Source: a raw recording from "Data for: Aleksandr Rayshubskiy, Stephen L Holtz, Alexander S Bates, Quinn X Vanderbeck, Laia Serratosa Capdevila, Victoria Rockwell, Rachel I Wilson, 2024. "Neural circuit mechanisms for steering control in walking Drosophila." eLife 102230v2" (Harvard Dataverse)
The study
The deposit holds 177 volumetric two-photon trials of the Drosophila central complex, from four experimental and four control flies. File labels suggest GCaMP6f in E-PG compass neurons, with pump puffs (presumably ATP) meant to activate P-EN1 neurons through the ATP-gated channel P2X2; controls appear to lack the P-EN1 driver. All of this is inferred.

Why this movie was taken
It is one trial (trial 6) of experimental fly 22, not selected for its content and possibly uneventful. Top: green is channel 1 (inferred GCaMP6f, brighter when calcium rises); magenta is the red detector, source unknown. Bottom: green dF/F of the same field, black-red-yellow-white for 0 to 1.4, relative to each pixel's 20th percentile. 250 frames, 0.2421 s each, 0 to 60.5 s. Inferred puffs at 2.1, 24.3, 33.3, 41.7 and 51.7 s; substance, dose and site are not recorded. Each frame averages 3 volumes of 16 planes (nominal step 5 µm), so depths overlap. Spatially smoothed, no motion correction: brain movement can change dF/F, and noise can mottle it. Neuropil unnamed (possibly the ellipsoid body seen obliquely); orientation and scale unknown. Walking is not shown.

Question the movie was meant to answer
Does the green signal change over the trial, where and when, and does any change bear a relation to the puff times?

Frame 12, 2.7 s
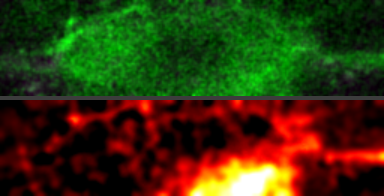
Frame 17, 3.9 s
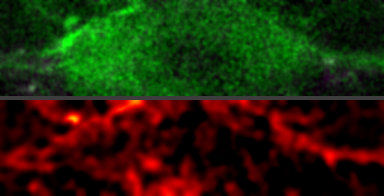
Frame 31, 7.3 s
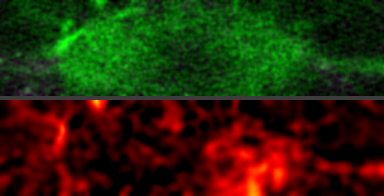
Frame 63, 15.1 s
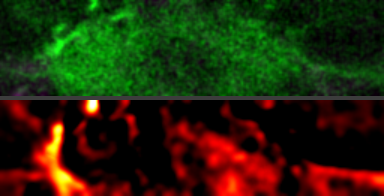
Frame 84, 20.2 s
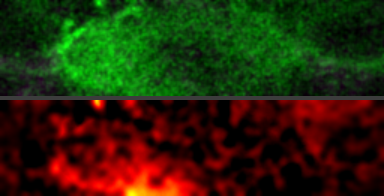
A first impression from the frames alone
The puff sets a fixed ring position instead of shifting the bump by a fixed amount. Seen: low far-flank calcium peaked within about 0.8 s of every inferred puff (2.7, 24.8, 33.8, 42.5, 52.2 s), whether the network was near baseline (puffs 2 to 4) or held a strong near-flank bump (puff 5). Raw GCaMP brightened there each time. Established: P-EN neurons normally move the bump through offset projections. Inference: a local ATP puff recruits the same few P-EN1 columns, which overwrite position. A uniform drive of one bridge side would instead be expected to give an endpoint that depends on the start.

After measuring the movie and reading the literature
Each puff resets the fly compass to one spot
In all 16 puffs given to three experimental flies, the brain's compass activity peaked at nearly the same place on the visible ring for that fly, and two control flies (17 logged puffs) showed no such response; the source paper's Methods already say the bump tended to jump to the same location.

What was not tested comes first. P-EN1 cells were not imaged and the pipette position is not in the deposit, so recruitment of the same few columns is inference. Only four of many experimental trials, from three of four flies, and two control trials were opened.

The fly's compass is a ring of E-PG neurons in which one patch of activity, the bump, marks heading. Here brief puffs reached a fly whose P-EN1 neurons, which normally push the bump around the ring, carry an ATP-gated channel. The first reader proposed that the puff sets a position rather than adding a rotation.

The observation holds. After 5 of 5 puffs the same lower right sector peaked at 0.56-0.67 s, with endpoints spanning 34-51 degrees; no shifted puff train matched it even with a free choice of sector. Only two of the five puffs met a clear prior bump. At the fifth, that bump fell from 0.49 to 0.02 as the site rose.

It repeats in 11 of 11 puffs in three other experimental movies. Of all 16, 12 had a clear prior bump, 10 of them more than 60 degrees away and on both sides; all 10 ended within 23 degrees of the fly's site. In fly 22 endpoint on start has slope 0.05, where a fixed rotation predicts 1. Two controls (17 puffs) have no puff-locked rise at any sector, though one is dim and the other often visits the lower right spontaneously.

Some measurements go the other way. In fly 22's seven clear-bump puffs the slope is 0.19, so the old bump may pull the endpoint a little; over three flies it is 0.03. The reset is brief: by 3 s the bump has usually moved on. The red channel rose too, 1.1-1.7 fold. One trial's shift test in a check mishandled its last puff; a check replaces it.

Could processing have made this? Averaging 16 planes and three volumes blurs depth and hides events under 0.24 s, and the lower ring is cut off, so angles are approximate, a jump cannot be told from a fast slide, and endpoints may look tighter than they are. None of that locks a threefold raw rise to puffs in experimental flies only. Movement at the puffs was at most 2.7 px.

The explanation I commit to is local drive of the same bridge columns plus ring competition. The source's Methods already say that 'the bump tended to jump to the same location in every trial', with the pipette near glomerulus 4 and puffs hand-timed to exploit it. Real, correctly read, and already published; only the start-against-endpoint numbers are added.

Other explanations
1) Fixed rotation from uniform drive of one bridge side: under 2%. It predicts slope 1; fly 22 gives 0.05 (n = 10) or 0.19 (7 clear bumps), all three flies 0.03 (12 clear bumps). Starts on both sides of the site (-158 to +114 deg) converge.
2) Motion, pressure or ATP acting without P-EN1 drive: under 2%. Both controls lack the response, though in fly 01 the same kymograph shows clear spontaneous bumps. Control fly 04 is dim with little ring visible on the right, so it is a weak control.
3) Preferred spontaneous site or field clipping: about 3%. Control fly 01 does visit the lower right unprompted, but without locking to puffs.
4) Off-target cells in the P-EN1 Gal4 line: about 10%, not testable here. The controls argue against P2X2 leak into E-PG.
5) Hand-chosen puff timing: makes starts lie away from the site; cannot itself make endpoints coincide.

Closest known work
Nearest, opened: PMC12279373, the source. Same deposit and same statement of a fixed landing site. What is left as new is only the number: start against endpoint for 16 puffs, slope near 0.
PMC9286743 (opened at passages): a model paper describing Kim et al. 2017, where local optogenetic stimulation of compass cells moves the bump to the stimulated place and it persists. Same principle; differs in stimulating E-PG cells directly and in the bump staying.
PMC5440168 (opened at passages): P-EN cells and angular velocity; no ATP-puff passage among the terms searched. PMC10881397 (opened at passages): ATP and P2X2, but in PFL2 cells. PMC10881393 (opened at passages): no matching stimulation found. Green et al. 2019, the procedure the source follows: not found or opened. PMC6320684 (tried as Green et al. 2017, from recall): not in the open collection.

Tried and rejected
Motion, saturation and repeated frames, chance timing, fixed rotation: rejected. A site chosen from the main movie could miss a different site in controls, so a check searched every sector: still none. The lean toward the old bump did not hold over three flies. Phase concentration is uninformative for control fly 04 (R 0.85 before, 0.78 after, mostly noise). Two control puffs are individually less clean: fly 01 at 13.5 s had a site rise of 0.46 and a 1.01 peak near the site at +1.03 s; its own spontaneous rises exceed 1.08 in 5% of windows.

